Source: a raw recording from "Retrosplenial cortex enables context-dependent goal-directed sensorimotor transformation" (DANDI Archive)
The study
Thirsty head-fixed mice learn to lick for water after a brief whisker deflection, but only during one of two background noises; licking after a tone is always rewarded. The authors ask how context changes cortical activity from sensation to movement.

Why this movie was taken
One of many sessions combining imaging with a blue laser aimed at one site per trial to excite inhibitory neurons (VGAT-ChR2, inferred). Awake mouse PB187; left dorsal cortex through the skull, widefield jRGECO1a dF/F (brighter: more population calcium; no single cells). Anterior right, midline along bottom; top right corner is outside the brain. Four 5 s trials are joined, so the picture jumps at 5, 10 and 15 s. Brown noise (whisker unrewarded). Tone 1 s, lick ~1.8 s, water; whisker 6, 11, 16 s, no licks. Laser 1 s from each stimulus: control site off left edge; then x,y 61,89%; 38,31%; 83,89%. Approximate atlas (%): whisker S1 36,42; S2 34,26; auditory 26,18; tongue/jaw M1 74,52; whisker M1/M2 70,81; retrosplenial 43,90. 0.1 s per frame (5 averaged), -3.0 to +9.4%. A bright laser spot is artefact; blood volume also alters brightness; no haemodynamic or motion correction.

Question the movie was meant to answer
Does cortical signal change around each stimulus, laser period and lick, where and when, and does it differ between trials?

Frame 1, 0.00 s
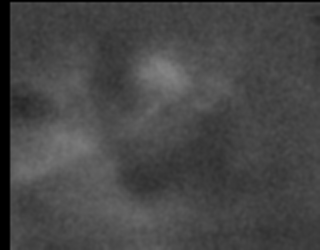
The dorsal cortex of an awake, thirsty mouse is idling before the tone, with patchy spontaneous activity. Each patch of jRGECO1a signal pools calcium from thousands of excitatory and other labelled processes, so it reports the activity of an area, slowed by the indicator and mixed with blood volume.

In other work, a whisker deflection travels through brainstem and thalamus to whisker S1, then within tens of milliseconds to S2 and whisker motor cortex; a tone drives auditory cortex, and licking engages tongue/jaw motor cortex along with orofacial feedback. Here the experiment compares a rewarded tone with whisker stimuli that brown noise makes worthless, while blue light should recruit ChR2-bearing inhibitory neurons to silence neighbouring pyramidal cells at one site per trial.

At present the most active patch lies anterior to S2 and whisker S1, probably in orofacial somatosensory cortex, perhaps reflecting small mouth or face movements. A second, broader band spans posterior cortex, probably visual and parietal areas, and reaches toward retrosplenial cortex. Cortex medial to whisker S1 is relatively quiet, and frontal motor areas, including tongue/jaw M1, sit near baseline. Such uneven activity is typical of wakefulness, although one frame cannot separate neurons from vessels.

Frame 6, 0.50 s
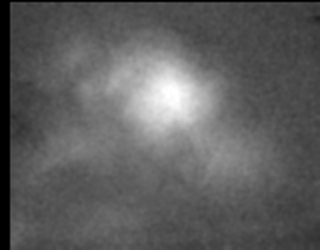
Orofacial or forelimb somatosensory cortex, anterior to whisker S1, fires two population bursts before any tone or laser, so this is spontaneous or movement-related activity. The first peaks at 0.1 s and fades by 0.2 s. At 0.3 s the area is nearly quiet and the neighbouring limb and frontal motor cortex dips below its surroundings. The second burst appears by 0.4 s and holds through 0.5 s, at about 9%, centred slightly more anterior and medial.

A weaker patch between tongue/jaw M1 and whisker M1/M2 accompanies both bursts and is broader by 0.5 s. In other work, sensory and motor maps of the same body part are reciprocally connected, so a small face or paw movement probably engages both, with sensory feedback reinforcing the signal; no movement is recorded here to confirm it.

Tongue/jaw S1 loses about three quarters of its signal between 0.1 and 0.2 s. That is fast, since jRGECO1a signals in visual cortex halve in about 0.4 s after a stimulus [PMC4846379], but the molecule itself releases calcium at about 14 per second at body temperature [PMC6422079]. Firing probably stops almost at once, with brain motion perhaps deepening the dip.

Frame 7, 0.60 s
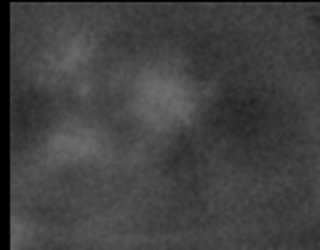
The second spontaneous burst in orofacial or forelimb somatosensory cortex ends abruptly, still before the tone or laser. Within 0.1 s its signal falls from the brightest in the field to a weak residue in the same place, so activity subsides locally rather than travelling into a neighbouring area.

The accompanying patch between tongue/jaw M1 and whisker M1/M2 also disappears, and cortex around tongue/jaw M1 drops below its surroundings, as frontal cortex did after the first burst. This shared rise and fall fits a sensorimotor network briefly engaged by a small movement, with inhibition perhaps helping to end it. Calcium clearance usually leaves a longer tail, and the whole field dims slightly, so motion or blood may add a little. They are unlikely to explain most of it: tongue/jaw S1 loses nearly 6% in 0.1 s, whereas in a calcium-insensitive recording from another mouse the same area never changed by more than about 0.7% in that time.

Weak patches near auditory cortex and in posterior, probably visual or parietal, cortex persist. They stand out mainly because their surroundings dimmed, and the auditory one cannot be a tone response yet.

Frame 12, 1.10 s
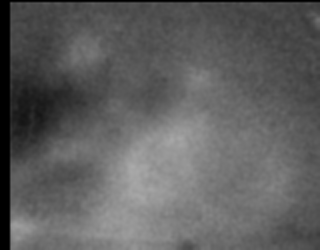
Auditory cortex becomes active as the tone starts. A compact patch there, almost gone at 0.9 s, appears at 1.0 s and persists at 1.1 s. Its timing and place fit thalamic input carrying the tone, although a weaker patch flickered there earlier.

Before the tone, a third spontaneous burst begins in forelimb or orofacial somatosensory cortex at 0.7 s. By 0.8 s it also engages cortex near S2 and whisker S1 and reaches between tongue/jaw M1 and whisker M1/M2, before fading by 1.0 s. This again suggests a sensorimotor network driven by movement.

At 1.1 s activity rises across medial cortex, strongest medial to whisker S1, probably in body somatosensory and parietal areas, and extends into retrosplenial and frontal cortex. With licking still about 0.7 s away, it probably reflects arousal or a startle-like movement. Edge shifts suggest brain motion contributes, and laser leakage is possible. Posterolateral, probably visual, cortex dims meanwhile; with the laser parked off the brain, inhibition cannot be assumed.

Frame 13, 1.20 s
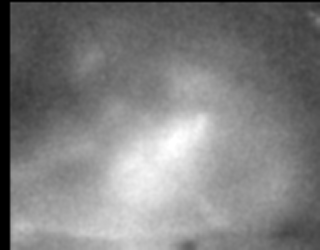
Body somatosensory cortex now fires strongly, about 0.2 s into the tone. The weak medial rise of 1.1 s grows into the brightest activity in the field, with a peak in probable forelimb or hindlimb S1 and a broader lobe posterior to it, in trunk and parietal cortex. Both lobes brighten in place, so the network intensifies rather than passing a wave along.

The mouse has probably made a tone-triggered postural or limb movement, whose sensory feedback adds to arousal input. The area-specific pattern argues against stray laser light as the main cause, and the rise is too fast for a blood-volume response, though motion may sharpen its edges.

Retrosplenial cortex, at about 7%, and the midline sinus rise nearly as much as limb S1, at about 8%. A calcium-insensitive recording from another mouse also brightens along the midline within 0.2 s of a tone, so part of this medial signal is probably movement or blood. Orofacial or forelimb cortex more laterally rises less, and tongue/jaw M1 only modestly, about 0.6 s before the lick. The auditory patch stands out slightly more than at 1.1 s. Posterolateral cortex recovers during the laser period, so its earlier dimming was not sustained inhibition.

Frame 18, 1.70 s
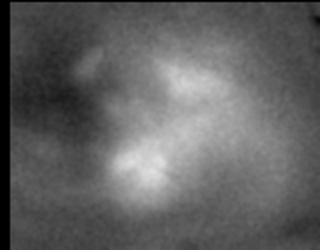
Body somatosensory activity peaks at about 1.3 s and then decays unevenly. Probable limb S1 falls first, to about two thirds of its peak by 1.7 s, while the trunk and parietal lobe behind it still holds over four fifths and is the strongest focus by 1.6 to 1.7 s. This lobe was already active at 1.2 s, so the shift reflects different decay times rather than a wave moving backward. Sustained postural feedback could keep it active, alongside slow indicator decay.

Orofacial or forelimb cortex strengthens by 1.4 s and stays raised as limb S1 fades, perhaps as the face and mouth prepare for the lick about 0.1 s away. Tongue/jaw M1 still shows only a modest, diffuse signal.

The patch at the border of auditory cortex and S2 grows against its surroundings until 1.6 s, more slowly than a sound-onset response. It may partly report arousal or movement, because in another session this mouse's auditory cortex also brightened after a whisker deflection. Retrosplenial and posterior cortex subside, and posterolateral, probably visual, cortex drops sharply at 1.7 s. Blood volume could contribute to the gradual dimming, but so abrupt a step, with a simultaneous change outside the brain, suggests motion too.

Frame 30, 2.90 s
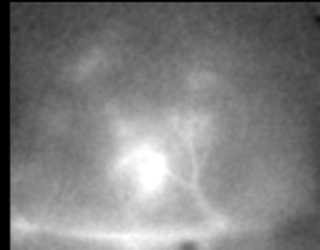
Orofacial or forelimb somatosensory cortex, already active before the lick, strengthens slightly by 1.9 s, just after it, stays active to about 2.6 s, then fades rapidly to a faint remnant at 2.9 s. Touch from the tongue, jaw and water probably sustains it, while the earlier part must reflect preparation, arousal or unrecorded movement. A broad, weaker signal reaches toward tongue/jaw M1 around 1.9 to 2.1 s and then declines, without forming a distinct motor focus.

Trunk and parietal cortex stays active throughout, then fires a strong new burst by 2.9 s. Because orofacial cortex is fading, this probably reflects a separate postural or limb movement.

Veins draining this region, and the midline sinus, brighten from about 2.1 s, unevenly at first and strongly by 2.7 to 2.9 s. Increased blood flow probably delivers better-oxygenated blood that absorbs less fluorescence, with motion adding flicker. A calcium-insensitive recording from another mouse brightens along the sinus around tone and lick in the same way, so this signal is mostly not neuronal.

Posterolateral cortex darkens again at 2.0 s and recovers by 2.3 s, after the laser ends, but the off-brain target and earlier partial recovery argue against simple release from inhibition.

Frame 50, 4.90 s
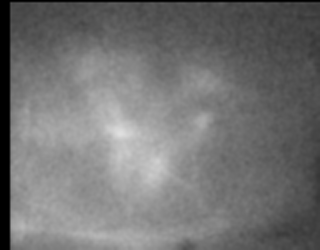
Trunk and parietal cortex reaches the peak of its post-lick burst by about 3.2 s, then subsides unevenly. Its signal falls until 3.5 s, lifts again at 3.6 to 3.7 s, spreads toward limb S1 at 3.9 s, and is about half its peak by 4.2 s. This probably reflects a separate postural or limb movement whose feedback ends, with indicator decay shaping the tail.

A narrow patch between auditory cortex and S2 stays active to about 3.9 s and then weakens. The tone ended at 2 s, so it is not a direct tone response; self-made sound, touch or arousal is possible.

A new, spontaneous pattern appears by 4.6 s: posterolateral, probably visual, cortex and a strip through S2 and whisker S1 brighten together, along with trunk and parietal cortex again and a small forelimb focus. By 4.9 s posterolateral cortex has eased but is still about twice its level before this event, and a compact focus lies at the medial edge of whisker S1, with no stimulus given.

The midline sinus dims at 3.2 s and rebounds at 3.6 s, by over 3% in 0.1 s. That is too fast for oxygenation alone, so motion contributed more than I suggested earlier, and the cortical lift at 3.6 s may share it.

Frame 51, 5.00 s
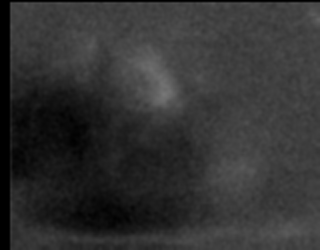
A new trial starts here, so the sudden loss of the limb, trunk and whisker S1 activity is a cut between recordings, not cortical silencing. The cortex is in a spontaneous pre-stimulus state: the whisker deflection and laser are still 1 s away.

Orofacial somatosensory cortex is the most active area, in a curved band along the anterior border of S2 and whisker S1. A fainter patch lies between tongue/jaw M1 and whisker M1/M2. The same pairing accompanied the bursts before the tone, which supports a linked sensorimotor network, probably engaged by small face or whisker movements. Auditory cortex shows only a weak patch, with no tone given.

Posterior cortex, probably visual and parietal, and retrosplenial cortex lie well below baseline, while frontal cortex sits near it. Reduced population activity could explain this, but so could greater blood absorption or the choice of baseline. Any later posterior dimming must therefore be judged against this low start before being called inhibition.

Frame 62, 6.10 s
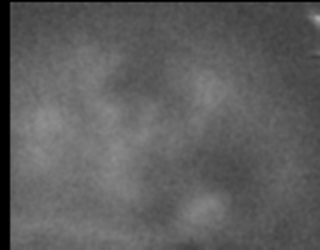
Forelimb or orofacial somatosensory cortex, anterior and medial to whisker S1, fires a spontaneous burst that grows from 5.2 s, peaks near 5.6 s and weakens by 5.9 s. Weaker activity extends into tongue/jaw M1, consistent with a small face or paw movement.

Posterior and retrosplenial cortex dims and recovers repeatedly before the whisker stimulus, so the low start I described was fluctuation, not a stable state. A compact patch, probably visual cortex, deepens by 5.7 s and is gone by 6.1 s; local reduced firing or blood absorption could explain it, but laser inhibition cannot.

Whisker S1 rises as the deflection arrives: it is at baseline at 5.9 s and about 2% above it at 6.0 s, while limb, retrosplenial and frontal cortex fall. This local start, before the wider response, is probably the touch input from the thalamus, although spontaneous activity had crossed nearby cortex at 5.8 s. By 6.1 s whisker S1 climbs further, but retrosplenial, parietal, auditory and posterolateral cortex rise too, so touch alone does not explain that pattern. Scattered laser light, arousal and motion may contribute. The medial spot near whisker M1/M2 is laser artefact; darker cortex just lateral may be inhibited, but one frame cannot show this.

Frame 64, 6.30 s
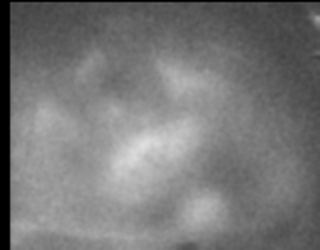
Body somatosensory cortex fires strongly about 0.2 s after the whisker deflection. Probable limb S1 leads at 6.2 s, then by 6.3 s the strongest point moves back toward trunk and parietal cortex, bordering whisker S1 medially. The same areas fired after the rewarded tone, so much of this response is probably not touch-specific but a startle-like body movement plus arousal. Seeing the laser is not needed to trigger it: in another session without a laser, a whisker deflection evoked a brief burst in the same limb and trunk areas of this mouse.

Whisker S1, which started first, keeps climbing to about 4.4% at 6.3 s beneath the stronger body focus. Its later rise could combine touch with feedback from whisker and body movement, and 0.1 s averaging blurs the two together.

Orofacial or forelimb cortex, a strip near auditory cortex, and posterolateral visual cortex also rise, without any lick.

Cortex flanking the laser spot near whisker M1/M2 brightens less than its neighbours. Recruited inhibitory neurons could be restraining it, but the lateral part was already dark before the burst, and artefact hides the target. The general brightening may include scattered light.

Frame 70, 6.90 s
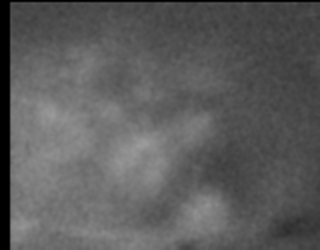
Body somatosensory cortex reaches its peak about 0.5 s after the whisker deflection, then winds down. Trunk and parietal cortex and limb S1 are both strongest at 6.5 s. Limb S1 drops first at 6.6 s, but trunk catches up by 6.8 s, and by 6.9 s both are weak. The lag of limb before trunk also followed the tone, yet it is much briefer here, so it only loosely supports a shared movement or arousal response whose feedback subsides. The midline sinus flares at 6.5 to 6.6 s and has halved by 6.8 s, probably from motion, which may exaggerate the peak.

Orofacial or forelimb cortex behaves differently from the tone trial: it fades from 6.3 s and is nearly quiet by 6.6 s, whereas it strengthened before the rewarded lick. This fits the absence of licking, but context and laser also differ. Whisker S1 peaks near 6.4 s and waxes and wanes through 6.8 s, suggesting some persistent whisker input. The strip near auditory cortex outlasts the orofacial response.

Motor cortex just lateral to the laser spot darkens further, consistent with recruited inhibition, yet frontal cortex dims broadly too, so local silencing remains unproven.

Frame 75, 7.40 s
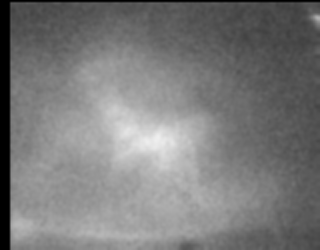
Body somatosensory cortex fires a strong second burst just after the laser ends, without any lick. The signal starts at 7.1 s along the medial side of whisker S1 and in limb S1, and these join into one intense focus by 7.4 s, with an arm reaching into posterior whisker S1. A delayed body and whisker movement is probable. A bright signal at the edge outside the brain and a brighter midline sinus from 7.2 s support movement, which may also inflate the cortical signal.

Motor cortex beside the target reaches its darkest at 7.0 s, then recovers by 7.1 s as the laser artefact fades. Diffuse activity follows around whisker M1/M2 by 7.2 to 7.4 s. This timing strengthens the case for release from local inhibition, and disinhibited motor cortex could help drive the burst. But orofacial or forelimb cortex, far from the target, also darkened at 7.0 s and recovered more slowly, so network-wide fluctuation or arousal remains possible.

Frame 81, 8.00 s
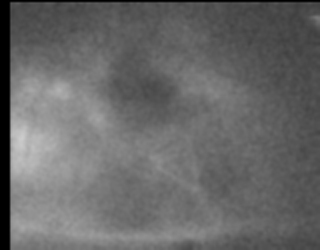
Body somatosensory cortex winds down as posterolateral, probably visual, cortex becomes the most active area, without stimulus or lick. The arm into whisker S1 weakens by 7.5 s, while probable forelimb S1 strengthens at 7.5 to 7.6 s, as if limb feedback outlasts whisker input. The burst then subsides: by 7.9 s limb S1 has fallen from about 6 to 3.5% and no longer stands out from its surroundings, although medial cortex stays above its level before the burst. The edge signal outside the brain also weakens, fitting a movement that is ending.

Visual cortex rises from 7.8 s and is strong by 7.9 to 8.0 s, with smaller foci in neighbouring lateral areas and along the posterior edge of whisker S1. It brightens separately rather than receiving a travelling wave; changed arousal, gaze or visual input is possible. A similar shift appeared late in the first trial.

The border of whisker and orofacial S1 stands out as darker from about 7.7 s and falls further by 8.0 s. The laser is off and targeted elsewhere, so direct inhibition is unlikely; reduced firing after the burst or greater blood volume could explain it.

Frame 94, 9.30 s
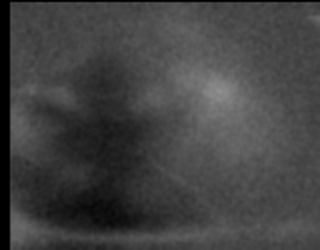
Cortex shifts from visual-dominated activity to an orofacial-led state, with no stimulus, lick or laser. Posterolateral, probably visual, cortex fades unevenly from 8.2 s, while the quiet zone at the whisker-orofacial S1 border deepens and widens by 8.4 s. A separate round patch in lateral visual cortex goes dark at 8.4 s and another in orofacial cortex at 8.6 s. Both recover by 8.9 s, when the quiet zone has shifted toward posterior whisker S1 and parietal cortex, and it flattens by 9.1 s.

By 9.3 s orofacial cortex, lateral to tongue/jaw M1, forms a compact active focus, perhaps with a small face movement. Meanwhile whisker S1, parietal and retrosplenial cortex fall steeply within 0.2 s. The same opposition preceded the whisker trial's stimulus at 5.0 s, suggesting a recurring spontaneous state.

Delayed blood flow after the 7.4 s burst could dim somatosensory cortex gradually, but these brief patches and the sudden drop are too fast for blood volume alone. Paused population firing is likelier, though motion may exaggerate the drop.

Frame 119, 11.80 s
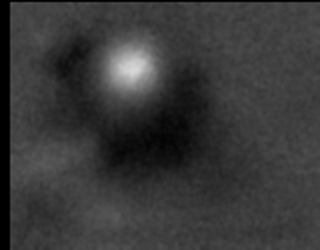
Inhibition around the laser target now appears to suppress somatosensory cortex, and the responses that followed the previous whisker deflection are missing. Whisker S1 shows no rise at 11.0 s, and limb and trunk cortex falls below baseline from 11.1 s and stays there through 11.8 s. The dark zone flanks S2 and extends through medial whisker S1 into probable limb S1, consistent with ChR2-driven inhibitory neurons silencing pyramidal cells and withholding their output from neighbours. It reaches roughly 2 mm from the beam; in other work such suppression spreads more than 1 mm beyond the light through lost excitation [PMC6892606]. Scattered light or blood-volume increase may add to it, and the bright target itself is artefact.

Posterolateral, probably visual, cortex behaves differently. It was active at 9.7 s, but after the trial cut at 10 s it dims by 10.4 s, rebounds and dims again by 10.8 s, all before the laser. It darkens further at 11.1 s, stays at the display floor to about 11.6 s so its lowest point cannot be read, and largely recovers by 11.8 s with the laser still on. Sustained inhibition alone cannot explain that.

The orofacial focus at 10.1 s gives way by 10.6 s to a spontaneous burst near S2 and whisker S1, with a small motor-cortex partner, possibly whisking. The weak S2 signal at 11.0 s may be its remnant or laser onset.

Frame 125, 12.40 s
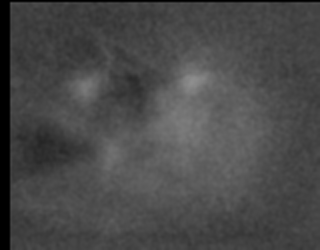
Somatosensory cortex escapes suppression as the laser ends and enters a modest rebound without any lick. The dark zone persists to 12.0 s, then suddenly spreads into auditory and posterolateral, probably visual, cortex, which had been relatively bright at 11.9 s. By 12.1 s medial somatosensory cortex is already recovering while the posterolateral part stays dark; by 12.2 s both are near baseline, posterolateral cortex regaining over 4% within 0.1 s. The area outside the brain and the midline sinus change little, so movement is a weak explanation. Lost excitation or a brief network-wide pause in firing, followed by its abrupt return, fits better.

Activity then returns along the medial border of whisker S1 at 12.3 s and broadens through limb S1 and trunk cortex by 12.4 s, with compact foci in forelimb or orofacial S1 and posterior to the target, beside auditory cortex. It reaches about 3%, less than half the burst after the previous laser. In other work, release from such inhibition raises firing for hundreds of milliseconds [PMC6892606], so rebound, movement or both may drive it. Cortex at the target's medial edge stays darker, suggesting slower local recovery or increased blood volume. Posterolateral cortex dims again, a fluctuation the laser cannot directly explain.

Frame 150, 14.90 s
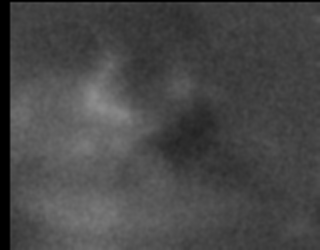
Whisker sensory and motor cortex fires a fresh burst at 12.9 s, after the rebound has mostly gone by 12.8 s and with no stimulus, laser or lick. Whisker S1 and S2 and the cortex behind them jump by about 3% together with a patch in whisker M1/M2, perhaps a bout of whisking; coming 0.9 s after the laser, it is more likely spontaneous than direct rebound.

Orofacial and frontal cortex then alternates between quiet and active states. A quiet band runs from anterior S2 through orofacial cortex toward tongue/jaw M1 at 13.2 s, lifts by 13.6 s, returns by 14.1 s and is deepest at 14.2 s. Swings this large and fast suggest population firing pausing and resuming together, as in slow fluctuations of quiet wakefulness, though motion may exaggerate them.

Orofacial or forelimb S1 next fires the strongest burst of this period, at 14.5 s, while trunk and parietal cortex behind it darkens. By 14.9 s limb S1 is dark and activity lies along posterior S2 and whisker S1, perhaps a face movement followed by whisking.

Cortex at the laser target's anteromedial edge stays dark to about 13.6 s, over 1.5 s after the laser. Nearby bright vessels suggest that blood-flow changes, and not only lingering inhibition, contribute.

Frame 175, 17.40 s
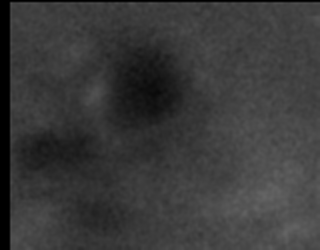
Whisker S1 and S2 respond as the deflection arrives in this fourth trial, which began at 15 s. A spontaneous burst had filled whisker S1 at 15.5 s, but the area was back near baseline by 15.9 s; at 16.0 s it jumps by 3%, centred on whisker S1 with S2 raised, and fades over about 0.6 s. That place and timing fit touch input from the thalamus, with the laser aimed far away. A focus just anterior at 15.9 s means coincidence cannot be excluded in one trial.

No limb and trunk burst follows: trunk cortex stays below about 3%, against 8% after the first deflection. Lost motor output could weaken the body response, as could lower arousal.

Inhibition around the frontal laser target probably silences motor cortex. Cortex between tongue/jaw M1 and whisker M1/M2 starts to dim at 16.1 s, is darkest at 17.0 s and regains its level before the laser by 17.3 s. That timing fits ChR2-driven inhibitory neurons suppressing pyramidal cells, then releasing them.

Orofacial S1, S2 and whisker S1 darken from 16.6 s and stay dark at 17.4 s, when posterolateral, probably visual, cortex also drops. This remote, shifting pattern outlasts the laser, so lost excitation, a spontaneous pause or blood volume is likelier than direct inhibition. The missing body burst after this laser weakens my suggestion that release alone drives such bursts.

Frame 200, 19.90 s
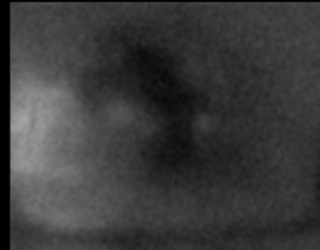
Sensory cortex leaves its quiet state and enters a series of brief, moderate spontaneous bursts, with no stimulus, laser or lick. The dark S2-orofacial zone has mostly lifted by 17.8 s, too soon for slow blood-volume change alone, and only partly returns at 18.2 s.

The whisker-orofacial S1 border then fires a compact burst at 18.6 s. Visual, parietal and retrosplenial cortex abruptly darkens around it at 18.8 s while the border site stays active. By 19.1 s activity fills whisker S1 and reaches limb S1, at about 4%, probably with whisking and body movement. Orofacial S1, dark from 18.7 to 19.1 s, flashes at 19.3 s, goes quiet with frontal cortex at 19.4 s and fires most strongly at 19.6 s. Such quick alternation suggests separate short movements or a network switching between firing and silence. By 19.9 s somatosensory cortex has fallen into a dark band, leaving two weak foci.

Visual cortex, mildly active at 18.6 s and lost at 18.8 s, returns by 19.1 s and stays bright as the other areas fade, so it is driven separately, perhaps by arousal or vision. The thin vessel crossing it stays dark, which suggests tissue calcium rather than blood.

Starting over 1.5 s after the laser, this activity is unlikely to be direct rebound, so the earlier post-laser bursts may also have been partly spontaneous.

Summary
Sensory, movement and arousal inputs activate cortical neurons, while ChR2-driven inhibitory neurons should quieten pyramidal cells near each laser target. jRGECO1a reports pooled calcium, mixed here with blood and motion, most of all along the midline.

Large activity changes occurred with and without stimuli. Orofacial or forelimb cortex burst repeatedly before the tone. After tone onset, a patch at auditory cortex appeared, then limb S1 and trunk-parietal cortex fired strongly (1.2 to 1.7 s); orofacial cortex strengthened before the lick and stayed active to about 2.6 s. The first whisker deflection raised whisker S1 at 6.0 s, then evoked a similar body-area burst (6.2 to 6.9 s), while orofacial cortex faded and no lick followed. With the laser on S2-whisker S1, whisker S1 did not rise and somatosensory cortex was dark from 11.1 to 12.0 s. With the frontal target, whisker S1 still jumped at 16.0 s, but no body burst followed, and nearby motor cortex dimmed from 16.1 s to a low at 17.0 s and recovered by 17.3 s. A strong body-area burst followed the second laser (7.4 s) and a weaker one the third (12.4 s), but moderate spontaneous bursts also came at 12.9 s and from 18.6 s, ending by 19.9 s with visual cortex active.

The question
Partly. Signal changes around tone and lick in auditory, body and orofacial cortex (1.0 to 2.6 s), after the first deflection in whisker S1 and then body cortex (6.0 to 6.9 s), and after the last in whisker S1 and S2 (16.0 to 16.6 s). Dimming near the target is clearest at 11.1 to 12.0 and 16.4 to 17.0 s, and weaker at 6.9 to 7.0 s. Trials differ: the body burst is absent during the third and fourth laser periods, the early whisker S1 rise is absent only with the laser beside it, and orofacial activity strengthened only before the lick. The cause is unresolved: each laser site has one trial, every whisker trial had a laser on cortex, and there is no rewarded-noise trial. In another session, a deflection without any laser evoked whisker S1 and body activity in this mouse, which fits a loss through inhibition here but does not prove it. The auditory patch is not tone-specific, since auditory cortex also brightened after that deflection. Comparable spontaneous swings (9.3, 15.5, 19.9 s), laser artefact, motion and blood limit attribution.

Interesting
1. Limb S1 faded before trunk-parietal cortex after the tone (about two thirds against four fifths of peak at 1.7 s). After the whisker deflection it led only briefly, at 6.6 s. This could be a startle or postural response with longer-lasting trunk feedback. Moderate confidence in the order after the tone, low after the deflection and for the cause. Test: body video across many laser-free trials.

2. Posterolateral, probably visual, cortex became or remained active as somatosensory activity waned (7.9 to 8.0, 19.9 s). Separate arousal or visual inputs could drive the two systems. Moderate confidence for the pattern, low for mechanism; at 19.9 s a vessel stays dark within bright tissue, favouring calcium. Test: pupil and eye tracking in darkness, with haemodynamic correction.

3. Darkening spread well beyond the target at 12.0 s, then largely lifted by 12.2 s, with over 4% regained in 0.1 s. Lost excitation or a network-wide pause could explain it. The area outside the brain and the midline sinus barely changed, and in a calcium-insensitive recording from another mouse lateral cortex never moved by more than about 1.2% in 0.1 s, so motion or blood alone is unlikely. Low to moderate confidence. Test: electrical recordings inside and outside the dark zone, plus motion-corrected imaging and ChR2-negative controls.

